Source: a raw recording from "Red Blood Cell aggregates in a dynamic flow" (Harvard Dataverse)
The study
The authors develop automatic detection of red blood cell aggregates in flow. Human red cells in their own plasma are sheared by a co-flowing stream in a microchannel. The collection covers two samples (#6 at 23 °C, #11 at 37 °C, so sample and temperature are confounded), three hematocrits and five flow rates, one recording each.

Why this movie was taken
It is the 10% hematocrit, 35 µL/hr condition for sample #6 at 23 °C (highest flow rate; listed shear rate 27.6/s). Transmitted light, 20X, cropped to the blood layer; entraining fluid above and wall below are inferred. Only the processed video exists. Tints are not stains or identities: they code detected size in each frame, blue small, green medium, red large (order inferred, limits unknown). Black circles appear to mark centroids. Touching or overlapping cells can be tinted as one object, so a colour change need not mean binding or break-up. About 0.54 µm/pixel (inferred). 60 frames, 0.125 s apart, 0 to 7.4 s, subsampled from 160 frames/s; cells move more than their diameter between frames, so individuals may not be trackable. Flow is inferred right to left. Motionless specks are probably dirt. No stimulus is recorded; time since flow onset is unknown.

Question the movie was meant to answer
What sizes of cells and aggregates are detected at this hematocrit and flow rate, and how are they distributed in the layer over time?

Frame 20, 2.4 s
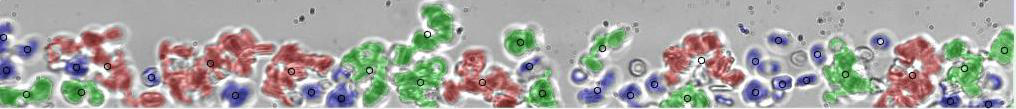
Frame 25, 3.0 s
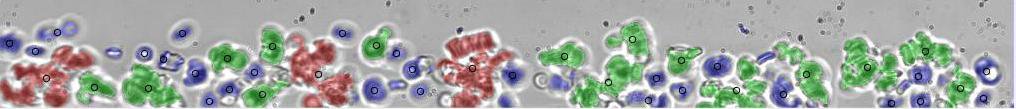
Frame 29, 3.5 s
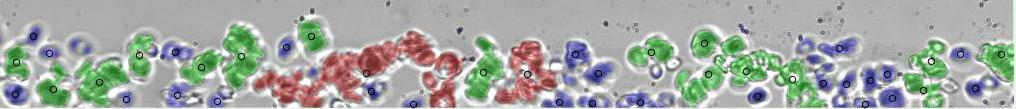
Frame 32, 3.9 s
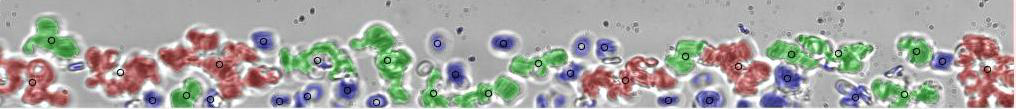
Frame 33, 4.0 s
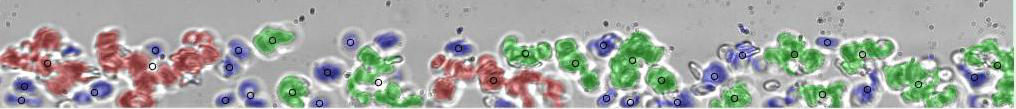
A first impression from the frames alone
A second riding clump is slow while touching a group and faster after separating. Seen: a compact, squarish clump can probably be matched from mid-view at 3.0 s to near the exit at 3.9 s. It sits on a large group at 3.1 s, is detected as its crown at 3.3 s, and is separate at 3.5 and 3.8 s. Estimated from its marks, its step is about 40 µm per frame up to 3.3 s and about 47 to 50 µm afterwards, at similar height. The earlier riding clump (1.8 to 2.8 s) kept 56 to 64 µm per frame through its contacts. Inference: this clump may have been held back by a real adhesive contact and then released, the drag signature missing from the first one. It could instead have changed depth, or the first matches could be wrong.

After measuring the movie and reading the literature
Red-cell clump speeds up, but not on release
One clump of red blood cells riding on the edge of the blood layer speeds up by about 15%, but it was slow in two frames when drawn apart from its neighbours and its speed-up began while drawn joined to them, so the movie does not show it being held and let go, and the cause of the speed-up is not settled.

Cells at the edge of a sheared blood layer travel at different speeds according to height and, by inference, depth in the 60 um channel (methods of PMC6053157). The question was whether one clump was held by a group it touched and then released. The deciding test, full-rate tracking with depth, cannot be run on this video.

The clump is real. With the size tint removed it is matched in nine consecutive frames (24 to 32), with steps of 75, 78, 75, 83, 88, 87, 88 and 92 px. Edge positions agree within about 5 px. The reader's speeds stand: a gain of about 15%.

The pairing with contact fails. Two of the three slow steps start from frames where the clump is drawn separate; three of the five fast steps start from frames where it is drawn merged. The reader skipped frames 28 and 30, both merged and fast. The cells beneath moved at about 70 px per frame, so the clump was already passing over them. A lone cell at similar height was equally slow, 79 to 85 px, in frames 23-26; that is one cell, but the reader named it as a refuting case. Separation brought no speed gain over 24 transitions in this movie (p=0.52, a noisy test) or 35 in 10H_Q10_6 (p=0.43).

What did cause the gain is open. The clump's top rises about 4-5 px by frame 27, and its steps follow height at 3.0-3.9 px per px, near the 3.45 expected from the listed shear. The earlier riding clump also goes faster as it rises. But eight correlated steps are few and the clump may be turning. Across 64 edge tracks here the relation is very shallow (-0.23 px per px) and null per track; in 10H_Q10_6 it is null. Height is therefore a candidate, not a finding. Depth is equally possible: lone cells near the edge ran from 52 to 138 px per frame.

Could the data's form have produced it? The contact states could: the overlay joins anything overlapping in projection, across depths, and the 8 frames/s excerpt hides what happens between frames. The speed gain itself is not explained by drift (0.0 px), though a change of flow rate is only weakly excluded.

PMC6053157 reports the velocity gradient and overlap at different depths, and remarks on break-up without a systematic study. The linked paper could not be opened. What is left is a description of one clump. Release from adhesion is not excluded, but nothing here needs it.

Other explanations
1) Height as sole or main cause, about 40%; depth change or rotation, about 40% together. All are in the class above. Depth could not be measured: the focus measure left only 4 cells.
2) Adhesive hold and release, about 7%. For: slower cells lie beneath; their early rise (about 70 to 77 px) partly parallels the clump's. Against: it slips past them throughout, is slow while separate and speeds up while merged; no gain over 24 + 35 separations. The main-movie test is weak (sd 8 px, so a gain of a few px would be missed), and a merged tint is only overlap in projection, so neither null excludes true bonds.
3) Drag from slower neighbours without adhesion, about 7%. Not separable from 2 at 8 frames/s.
4) Wrong matches or different clumps, about 3%. Against: nine frames, correlation and edge positions agreeing within about 5 px.
5) Pulsation of the whole stream, about 3%. Per-pair residuals wander by up to about 13 px but come from a measure with many wrong matches, so this is only weakly excluded.

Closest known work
PMC6053157 (passages opened) is nearest: same group, apparently the same set-up (two-fluid channel, same flow rates, 10% H, 160 frames/s). Same: the velocity gradient across the layer, overlap at different depths, break-up as a remark. Different: no single-clump speed, slip or release. Left as new: only the description of one clump's eight steps, with no established cause. PMC5355999 (passages opened): aggregates in a T-bifurcation, naming missing depth-resolved velocity as a limit; no riding clumps. PMC5554189 (abstract only): red-cell adhesion at equilibrium, not release in flow.

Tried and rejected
Patch correlation on tinted images and a two-step search failed on a clump visible by eye and were dropped. A dense search per frame pair gave broad, largely spurious steps; used only as a weak pulsation check. One larger run returned no output. Focus as a depth proxy left 4 cells. The two 10H_Q10 measures differ: of 28 long lone-cell tracks 21% changed speed by 15% or more, of 50 edge tracks none did; the wrong-match rate of the first is unknown. An apparent never-merged edge track, f39-49, with steps 81, 77, 83, then 94-102 looked like a free control, but on viewing the cells it may change identity around f40-43, so it is not used. In a check 'merged' means only a large (red) tint, and many of the 64 tracks may contain wrong matches.

